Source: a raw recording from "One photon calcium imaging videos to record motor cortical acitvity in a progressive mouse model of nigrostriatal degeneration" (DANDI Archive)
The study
The authors use MitoPark mice, which gradually lose nigrostriatal dopamine neurons, and control mice. They image primary motor cortex (M1) repeatedly at several ages during a reach-to-grasp task, to follow cortical activity and skilled movement as striatal dopamine declines.

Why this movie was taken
It is one of many sessions in that series, not chosen for its content. A MitoPark mouse (ncb1789, 18-week age point) moves freely. M1 neurons, listed as layer 5 intratelencephalic, carry virally delivered GCaMP6f (CaMKII; brighter when calcium rises) and are seen from the side through a prism GRIN lens with a head-mounted one-photon microscope. Left: fluorescence at fixed contrast, with out-of-focus glow; any blood vessels look dark. Right: same field, local dF/F minus its 25-pixel blur, zeroed at each pixel's 25th percentile, -0.3% (black) to +3.6% (white); field-wide changes are removed, and vessel edges can show with motion or width changes. Recorded at 20 Hz, 7 raw frames averaged per frame (0.35 s); a 0-59.45 s excerpt from a longer session. No motion or bleaching correction; scale and reach times not given; orientation may be rotated or mirrored.

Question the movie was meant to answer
Which cells in the field change their calcium signal during this minute, when, where and how often?

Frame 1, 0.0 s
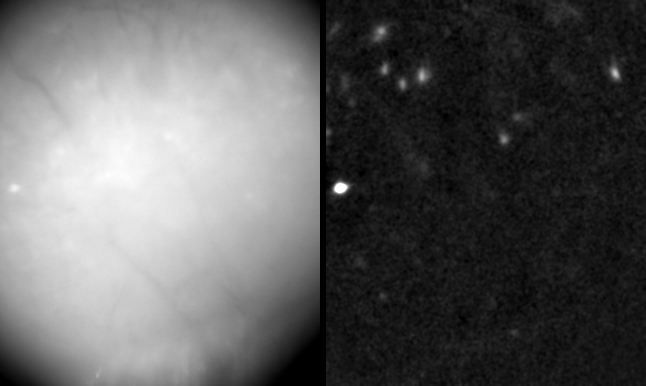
The system is a patch of primary motor cortex in a freely moving MitoPark mouse, where layer 5 intratelencephalic neurons send output to other cortical areas and to the striatum [PMC8906739]. That striatal target is progressively losing its dopamine input in this line, which could change how the circuit recruits these neurons during skilled reaching. When a neuron fires, voltage-gated channels admit calcium, and GCaMP6f binds it and brightens within tens to hundreds of milliseconds, then fades over roughly a second after an isolated burst, longer if firing continues. The minute ahead tests which cells do this, and how often.

At the start activity is sparse. One neuron near the field's edge is about 8% above its own quiet level. That is far past the 3.6% ceiling of the local dF/F display, so "saturated" here means clipped by the display, not indicator at its limit. It is probably firing a strong burst or is late in one. A loose cluster of about four neurons, a distant single cell and a pair between them carry weaker calcium elevations. Most of the field is flat, meaning no resolved local rise there rather than no neurons. Dark blood vessels cross the tissue, of a type that cannot be told without scale or flow. One frame cannot tell rising from decaying calcium, nor whether the clustered cells fired together.

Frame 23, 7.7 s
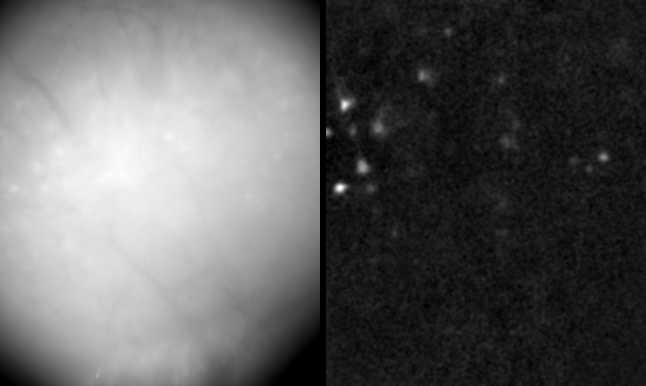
Activity passes between different neurons while whole-field fluorescence varies by less than 1%, so individual cells seem to be firing brief, separate bursts. The strong edge neuron still brightens, to about 10% at 0.3 s, then falls in steps to about 1.5% by 5.2 s, rebounds at 5.6-5.9 s and climbs again by 7.7 s. A stepped, reversing decline fits several bouts of spiking better than one burst clearing.

Three of the four clustered cells lose roughly half their signal by 1.4 s, while the fourth peaks near 1.0 s and lingers, so they do not switch off together. The lower neuron of the central pair dims and brightens repeatedly, with peaks near 2.8, 3.8 and 6.3 s. Two neurons elsewhere peak near 3.5 s. A neighbour of the edge neuron peaks at 3.1 s with a thin process, probably a dendrite, and a cell at the field's extreme edge fires strongly from 4.5 to 6.6 s.

By 7.7 s activity gathers around the edge neuron, where that neighbour brightens again and another climbs from about 6.6 s. Shared input could recruit them, but chance overlap is possible, and without reach times neither can be tied to movement. The deeper-shaded half of the field shows only weak, scattered rises.

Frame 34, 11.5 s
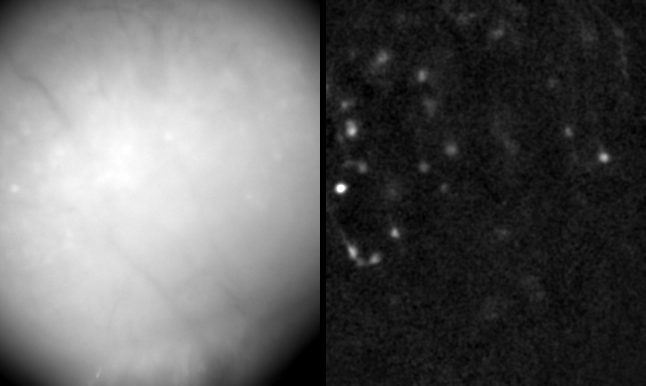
The local group around the edge neuron now fires in overlapping but staggered bursts, while recruitment broadens across half of the patch. The edge neuron eases to about 3% at 8.4 s, climbs to about 6% by 9.8 s and is still near 5% at 11.5 s, so repeated spiking probably keeps replenishing its calcium. Two of its neighbours dim by 8.4-8.8 s, then are both bright at 9.4-10.1 s, although the nearer recovers first. As they fade, the tissue between them brightens, peaking near 10.5-11.2 s. This modestly favours partly shared drive over chance, with each cell's own inputs setting its timing.

The extreme-edge cell fires again at 8.4 s, as does a more distant neuron, and a central one is active only briefly around 9.4-10.1 s. By 11.5 s several scattered cells are weakly active together and the far neuron has rebounded, perhaps reflecting wider input, with no reach time to test that.

A curved signal with bright knots emerges from 8.8 s, flickers and strengthens by 11.5 s. It could be active cells with a neurite, but a vessel edge shifting with brain motion is possible; a thin arc elsewhere at 11.5 s looks more vascular.

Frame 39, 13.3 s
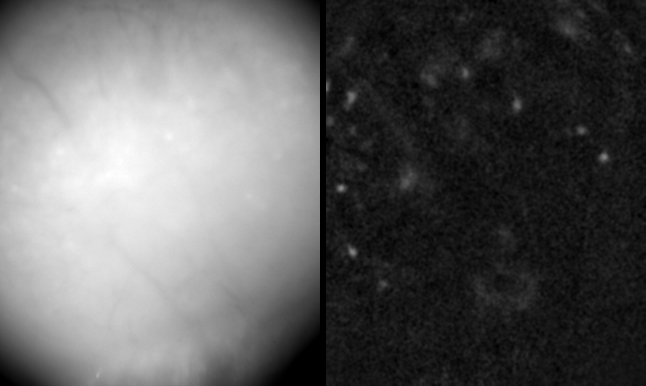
The broad activity of 11.5 s subsides and a different, smaller set of neurons takes over, so the patch again passes activity between cells. The edge neuron's calcium drops steadily from saturation to a weak signal by 13.3 s, a decline compatible with GCaMP6f clearance after spiking greatly slowed or stopped. Several neighbours and central cells fade over the first second, as expected if a common drive waned, although indicator decay alone gives similar tails.

As they fade, a previously quiet neuron rises from 12.2 s, peaks around 12.6-12.9 s, then weakens. Near the far neuron, one cell dims while its immediate neighbour brightens to a peak near 12.9 s; the far neuron declines only slowly.

The curved signal's two knots now separate: one rebrightens at 12.9 s with its thin tail while the other vanishes. This favours two neurons, one perhaps with a neurite, over one shifting vessel. Diffuse patches at 13.3 s, including a faint ring in the quieter half, are probably out-of-focus cells or neuropil, though motion could contribute.

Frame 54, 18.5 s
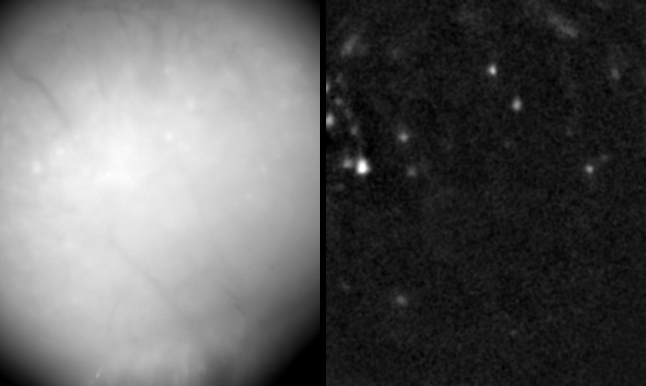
Activity moves into a compact group of neurons along one side of the patch, and the group fires in a staggered order rather than as a unit. One member at the extreme edge is already active from 13.6 s and fires again at 15.7 s; three neighbours that were silent at 15.0 s join it by 16.1-16.4 s, then fade at different rates. As they dim, an adjacent neuron, dark at 16.1 s, rises by 16.8 s and exceeds the display ceiling by 17.5 s. It dips at 18.2 s and brightens again by 18.5 s, and it shows in raw fluorescence, so it probably fires in at least two strong bouts. A cell beside it then joins. Shared local drive could explain this succession, but chance overlap remains possible.

Elsewhere, two central cells are active mainly from 14.0 to 15.7 s. A farther neuron fires repeatedly, with peaks at 14.3, 15.4 and 17.8 s, while another brightens only by 18.5 s. Faint tails on the two strongest cells may be dendrites, although glow or motion could produce them.

The ring in the quieter half largely disappears by 14.0 s, which leaves its origin unresolved.

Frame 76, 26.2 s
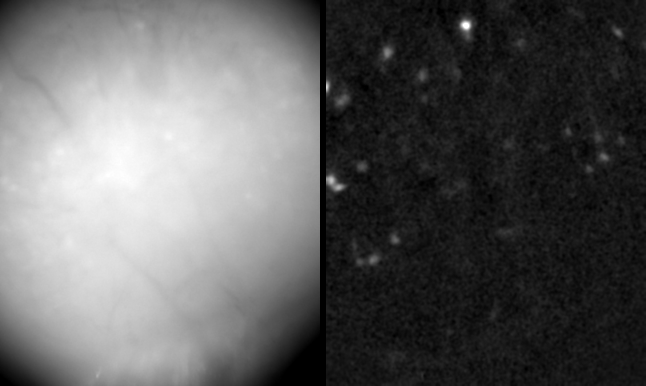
The patch quiets almost completely by 22.4 s, then recruits a new and wider set of neurons. The strong neuron of 18.5 s is at its brightest at 18.9 s, fades by 20.6 s and then rebounds at 21.0 s, so it fired a further brief bout before its calcium cleared. It is nearly silent at 23.8 s and fires again from 24.1 s. Two others burst more briefly: an edge neighbour strong at 19.9 s is down by about half at 21.0 s, while a cell farther into the quieter half peaks at 20.3 s and outlasts it before fading by 22.4 s.

From 22.8 s, different cells lead in turn. One near the old edge group peaks first, at 23.1-23.4 s. By 24.8 s another cell, weak at 23.8 s, is near the display ceiling, the original edge neuron has fired again, and a distant group of about four has brightened. A neuron far from all of these rises from 24.5 s and is strongest by 26.2 s. That spread fits renewed wider input, though independent bursts could overlap.

A thin line reaches from one of the 24.8 s neurons toward the reactivated one, and similarly tilted faint lines accompany other active cells. These are probably dendrites, possibly apical given the side view, although motion could contribute.

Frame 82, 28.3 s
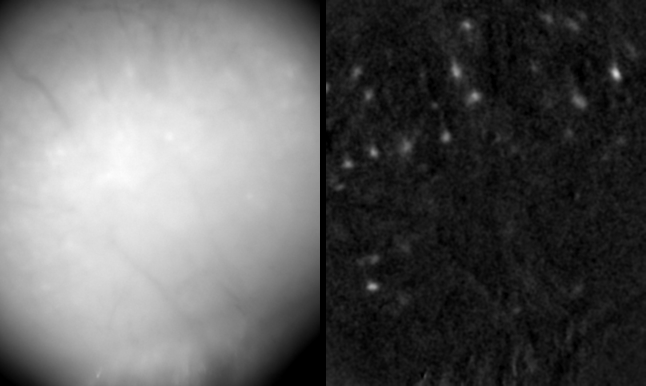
The patch hands activity from the earlier set of neurons to a new, widespread one. Most previously active cells weaken by 26.9 s; the strongest fades more slowly, and a neighbouring pair in the quieter half stays active to 27.6 s.

From 27.3 s, recruitment is staggered. A central neuron peaks at 27.3-27.6 s and is nearly gone by 28.3 s, as expected for GCaMP6f clearance after a short burst. An edge neuron peaks at 27.6 s, and a cell near the central one rises as that one dims. By 28.3 s several more neurons are bright across the active half, and one beside the fading pair has taken over.

A thin line joining the two central cells persists as the first soma fades, so it is probably the second cell's dendrite; its tilt, shared by other tails, supports apical dendrites.

Vessel and border streaks from 27.6 s suggest tissue motion. The mouse may be moving, which could accompany the recruitment, but motion may also alter some weaker signals.

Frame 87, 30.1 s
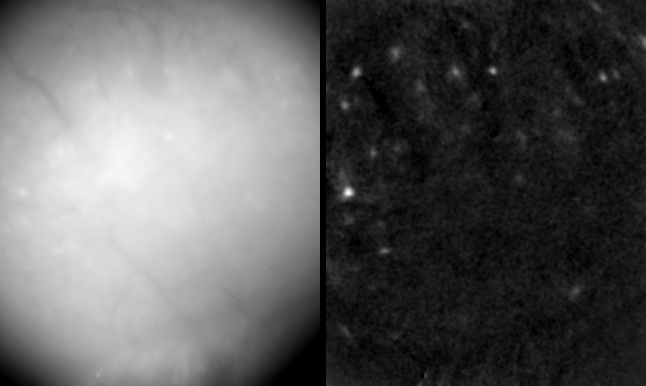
The patch's widespread activity narrows, with one newly recruited neuron coming to dominate. This cell is not distinct at 28.7 s, appears at 29.0 s and saturates by 29.4 s, bright enough to show in raw fluorescence, so it probably fires a strong burst. It is only beginning to decline at 30.1 s.

The other neurons turn over individually. The bright edge neuron of 28.3 s gives way to its immediate neighbour by 29.0 s, and the strongest cell in the quieter half fades by 29.4 s. Two upper central neurons stay elevated for more than a second, then weaken, while a smaller cell beside them rises from 29.4 s and peaks near 29.7 s. Such staggered timing again argues against one uniform drive.

Vessel and border streaks peak at 28.7 s and largely clear by 29.0 s, so the tissue probably shifted briefly. Many somata stay bright afterward, so their signals mostly reflect calcium. Movement could have accompanied this recruitment, but no behavioural timing tests that.

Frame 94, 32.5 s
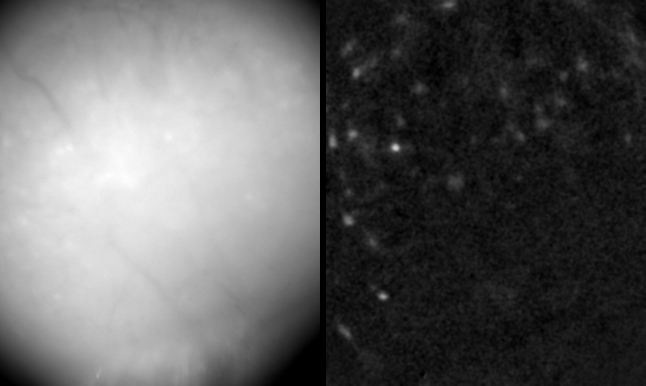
The patch passes its dominant activity from one edge neuron to another, then to a cell between that edge and the centre. The neuron that saturated at 29.4 s fades progressively, halving in about 0.7 s, and is nearly silent by 32.5 s, as expected for GCaMP6f clearance once spiking slows. As it declines, two immediate neighbours light up at 30.4 s. One lasts to 30.8 s, while the other drops out sooner and fires again by 32.5 s, so adjacent cells keep their own timing.

Farther along the edge, two adjoining neurons fire in succession: one peaks at 31.1 s and fades, the other rises from 31.5 s, is near the display ceiling at 31.8 s and has lost about 40% of that signal by 32.5 s. A more central neuron, faint at 31.8 s, is the strongest cell by 32.5 s, at about 2.7%, probably at burst onset, amid scattered weaker activity.

Broad central glows at 30.4-30.8 s probably come from out-of-focus cells or neuropil, with motion possible. Elongated cells and tails now tilt differently around the field, often following its rim, so lens aberration may contribute; this weakens my earlier inference of shared apical dendrite orientation.

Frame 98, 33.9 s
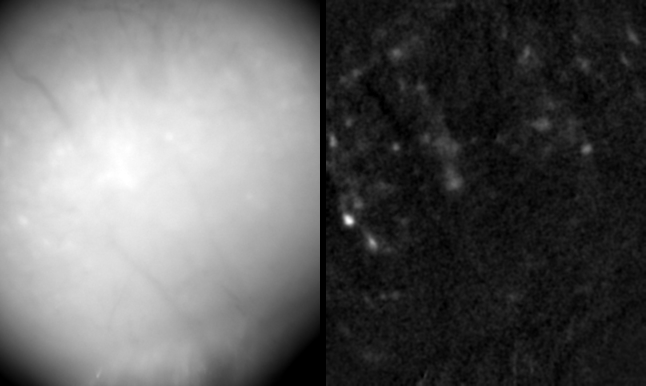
The patch shifts its strongest activity from the more central neuron back to the edge, where two neighbours now fire together. The central neuron's calcium holds to 32.9 s, then falls to a weak signal by 33.9 s, with a small rebound at 33.6 s, so a short burst with perhaps a few late spikes is likely. One edge neuron brightens at 32.9 s, eases, then rises to a higher peak, about 2.9%, at 33.9 s before its earlier calcium clears, suggesting a second bout of spiking. Its neighbour rises mainly after 33.6 s and joins only that second bout, so any shared drive is intermittent. Farther along the edge, two earlier active cells fade.

Two adjacent upper cells peak in succession, at 32.9 and 33.2 s, while another edge cell is strongest at 33.2-33.6 s.

A broad central band appears abruptly at 33.9 s. It may be out-of-focus cells and dendrites or neuropil, but the parallel vessel darkens simultaneously, so tissue motion or a vessel change is equally plausible.

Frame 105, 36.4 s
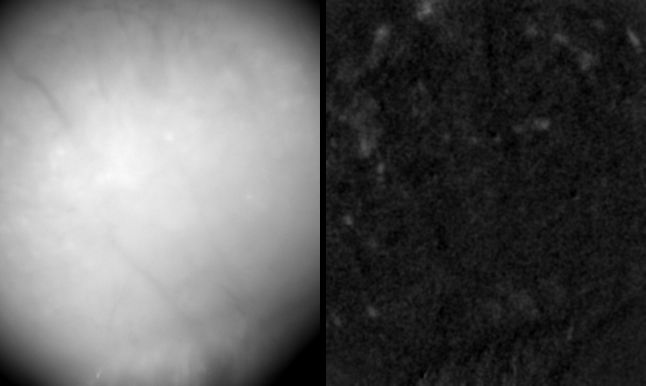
The patch winds down from strong edge firing to weak, scattered activity, with only brief recruitment in between. The paired edge neurons dim together to 35.3 s, then separate: one is nearly silent by 35.7 s, while the other steps up again at 35.7 s and fades by 36.4 s. It probably fired a few more spikes, so their shared bout did not bind them afterwards.

As they decline, an upper neuron brightens by 34.6 s. Its immediate neighbour joins strongly at 35.0 s but has nearly faded by 35.7 s, while the first remains bright before weakening, so adjacent cells again keep separate timing. Small cells near the edge and centre appear around 35.7-36.0 s, mostly too weakly to suggest strong bursts. A far-corner cell stays elevated throughout. Whole-field fluorescence also drops by about 1.4% between 34.3 and 35.0 s and stays low, so the quieting may extend to out-of-focus cells and neuropil, though blood volume or motion could contribute.

The central band fades by 34.6 s. The nearby vessel darkens again at 36.0 s without the band returning, which modestly weakens a purely vascular explanation. Diffuse patches beside that vessel and lower-border streaks at 36.4 s may still reflect tissue motion.

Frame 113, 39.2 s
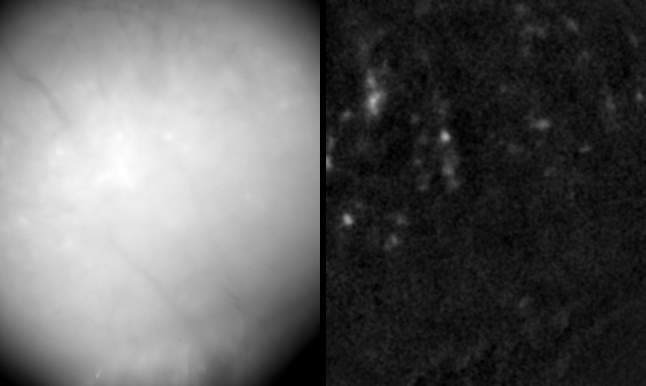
The patch recovers from its lull by recruiting neurons in succession, almost all in its active half, while the quieter half stays nearly flat. After brief activity in two upper neurons at 36.7 s, two edge cells become bright by 37.4 s and then weaken. An upper central neuron and a lower cell peak near 37.8 s. The lower cell has largely faded by 38.8 s, just as its neighbour toward the edge, weak at 37.8 s, peaks and then eases, which again shows separate burst timing. Another lower cell flashes between them at 38.5 s.

By 38.8 s a central neuron lights up with dimmer signals below it, and by 39.2 s a cluster near the edge becomes strongest. Raw fluorescence rises by about 1% across the whole field from 36.8 to 39.2 s, not only in the central glow. Out-of-focus cells or neuropil may be joining through wider drive, but blood volume or illumination could do the same.

A thin process above the central neuron shows at 38.8 s and fades by 39.2 s while the soma stays bright. It is probably a dendrite whose calcium clears faster, though motion of a nearby fine vessel could contribute.

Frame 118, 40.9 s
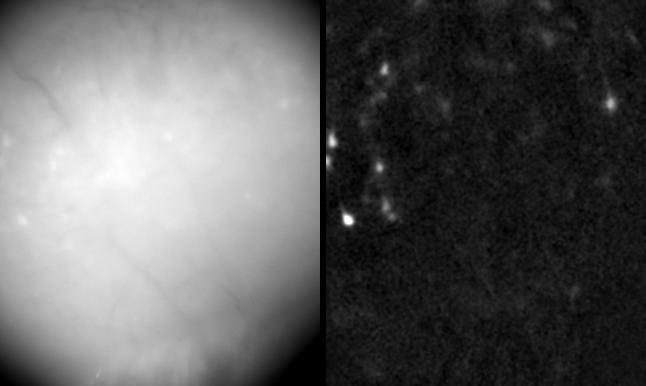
The patch hands activity from the clustered and central neurons to several sharply active single cells. Within the cluster, one cell brightens as a distinct spot at 39.5 s before the group fades in stages, while the central neuron is nearly silent by 40.2 s, compatible with GCaMP6f clearance after spiking slowed.

A neuron at the extreme edge saturates by 39.9 s, then weakens as its neighbour rises to exceed it by 40.9 s. Farther along that side, a neuron dips until 39.9 s, rebounds and saturates by 40.9 s, probably a second burst. An upper cell and another between these groups emerge by 40.6 s, as does a neuron far across the patch. Their overlapping rises could reflect wider shared drive, but their staggered onsets also fit independent inputs.

A thin line from the first edge neuron fades by 40.6 s, while the far neuron gains a differently tilted tail by 40.9 s. These may be dendrites, but their differing directions give no support to a common apical orientation.

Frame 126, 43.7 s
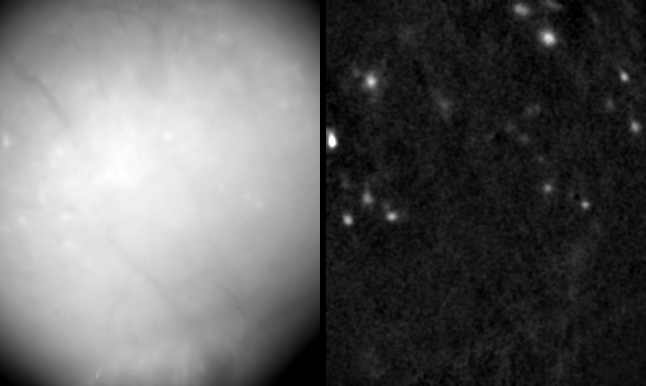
The patch spreads its activity from the edge group to a wider set of neurons, but each keeps its own timing. At the extreme edge, the neuron that had just overtaken its neighbour climbs unevenly, roughly doubling to about 5% by 43.4 s although the display clips it, so it probably fires repeated bursts whose calcium adds up. The neighbour fades and is gone by 42.7 s. Farther along, the other saturated cell eases, peaks again at 42.3 s and is moderate by 43.4 s, while the cell between these groups fades by 42.0 s. A nearby pair alternates in strength, then its lower member stays active.

In the upper group, one cell fades as two neighbours brighten by 42.0 s; only one of these strengthens to 43.7 s. The far neuron also weakens as two nearby cells join successively, from about 42.0 and 42.7 s. An upper cell ramps up over about 2.5 s, more like accumulating spikes than one burst. Additional cells on that side are active by 43.7 s. Wider input could contribute, and whole-field fluorescence drifts up by about 0.5%, but the staggered onsets show no single synchronous event.

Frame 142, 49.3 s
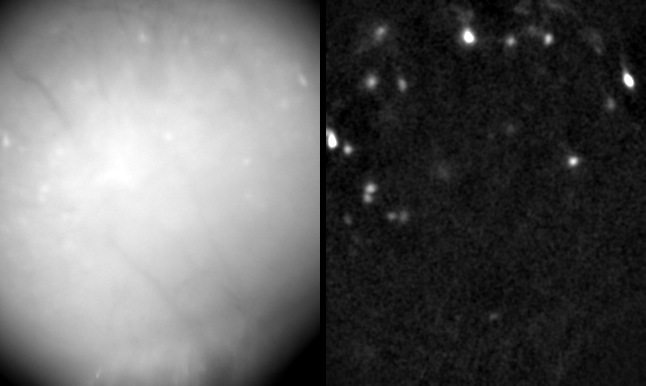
The patch sustains repeated firing in its edge group, then adds new upper and far-side neurons to reach its broadest activity so far. The extreme-edge neuron stays above the display ceiling but is not steady beneath it: it peaks near 6.5% at 45.8 s, falls to about 3% by 47.9 s and recovers to about 6% by 49.0 s, so it fires in separate bouts. Farther along, three group members follow their own courses and then overlap. One strengthens from 44.8 s, a neighbour dips before rejoining at 45.1 s, and a third peaks at 44.1 s and fades. Between 46.2 and 46.9 s all three step up almost together, which favours some shared drive, then peak at 46.9-47.9 s. All dim by 49.3 s, when adjacent cells appear.

On the far side, one neuron is active mainly from 44.8 to 46.9 s and fades as another exceeds the ceiling from 47.6 s, probably in a strong burst. An upper neuron emerges at 47.2 s and becomes very bright by 48.6-49.3 s, while another far cell brightens, dips and brightens again. The quieter half shows only a brief spot at 46.5 s. Whole-field fluorescence is raised by about 0.5-1.3% throughout, so out-of-focus cells or neuropil may also be more active, though blood volume could contribute.

Several newly active cells carry tails leaning broadly the same way. This modestly favours dendrites, although lens aberration remains possible.

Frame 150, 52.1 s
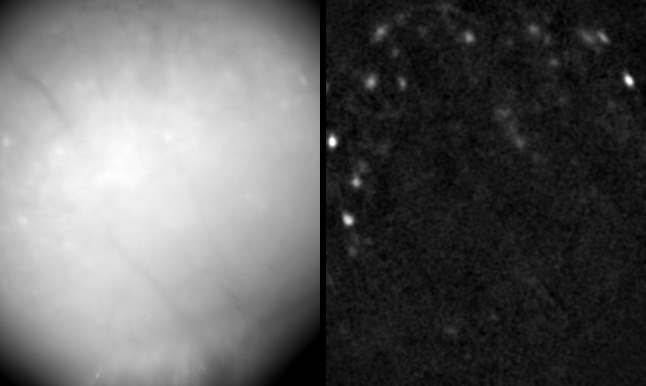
The patch reaches the peak of its late activity at about 50 s and then lets most of it decay, while the edge group passes firing to new members. The adjacent edge cells active at 49.3 s fade largely by 50.4 s. A lower edge neuron rises from 49.7 s, peaks near 50.0-50.4 s and weakens, then its faint neighbour becomes strong by 51.8 s and another cell above joins by 52.1 s. Shared local input could drive this succession, though each cell again keeps its own timing.

The extreme-edge neuron and the far-side neuron first climb to their highest levels, about 7-8%, at 50.0-50.4 s and then decline smoothly, halving in about 2 s, so their spiking probably slows sharply from there. The upper neuron begins falling from 49.3 s and is modest by 52.1 s, while an isolated far cell fades within about a second, compatible with GCaMP6f clearance. Two upper cells dim and rebrighten at 50.8-51.1 s, suggesting further firing.

Whole-field fluorescence peaks at 50.4 s and drops by 2% by 51.1 s, but the tissue also shifts then, so this may be motion as well as wider activity. Forked tails on the lower edge cell could be dendrites, but they are clearest in that same frame. The faint central band at 52.1 s is similarly ambiguous, because a vessel edge appears simultaneously.

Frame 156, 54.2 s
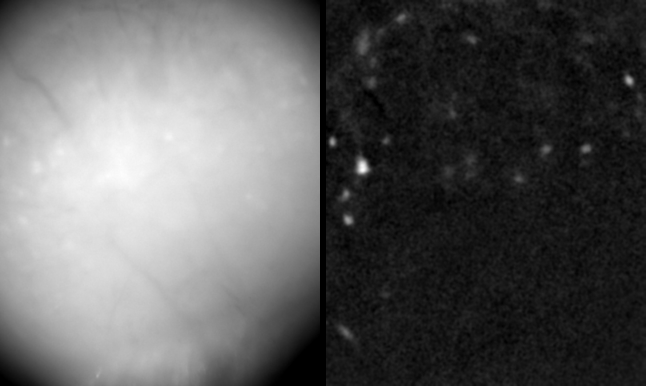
The patch keeps passing strong firing along its edge group while a brief spread of central and upper activity subsides. One edge cell peaks at 52.5 s and is largely faded by 53.2 s, as the cell between it and the lower edge neuron rises to a peak near 53.2-53.5 s. The lower neuron rebounds at 53.5 s, probably a second burst. A neighbour above, weak from 53.2 s, then jumps to saturation by 54.2 s and shows in raw fluorescence, so it probably begins a strong burst. The sequence could reflect local shared drive, but does not show that one cell excites the next.

The extreme-edge and far-side neurons keep declining gradually, supporting slowed spiking. Two adjacent central cells fire in succession, near 52.5-52.8 and 53.5 s, and three others further across become distinct by 54.2 s. An elongated signal in the quieter half persists from 53.5 s, probably a neuron.

The central band's upper end brightens at 52.5 s, then largely vanishes by 52.8 s. An edge-side vessel darkens from 53.2 s, through motion or a width change.

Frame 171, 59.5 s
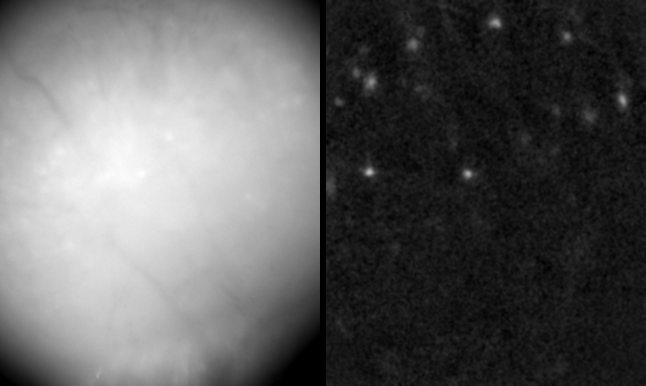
The patch lets its edge-group bursts decay and shifts activity toward central, upper and far-side neurons. The saturated edge neuron stays bright to 55.3 s, then fades almost completely by 58.8 s, compatible with GCaMP6f clearance once spiking slowed. A slightly offset cell bright there at 59.5 s is probably its neighbour. The extreme-edge and earlier far-side neurons also finish their long declines.

In a central pair, the lower cell leads at 55.3 s, the upper overtakes by 56.0 s and both weaken by 57.7 s. Only the lower fires strongly again by 58.8 s, so any shared input does not bind them. Two adjoining upper edge cells burst together at 57.0-57.4 s; a further cell nearby, active at 56.0 s, bursts again at 58.8 s. A top neuron peaks then too, and a far-side cell emerges by 59.5 s.

One neuron at the border of the quieter half bursts clearly at 57.0 s, with a thin tail, and clears within about a second; elsewhere that half shows only brief, weak signals. Over the minute, staggered, often repeated single-cell bursts dominate locally; without reach times or controls, neither movement nor dopamine loss can be credited.

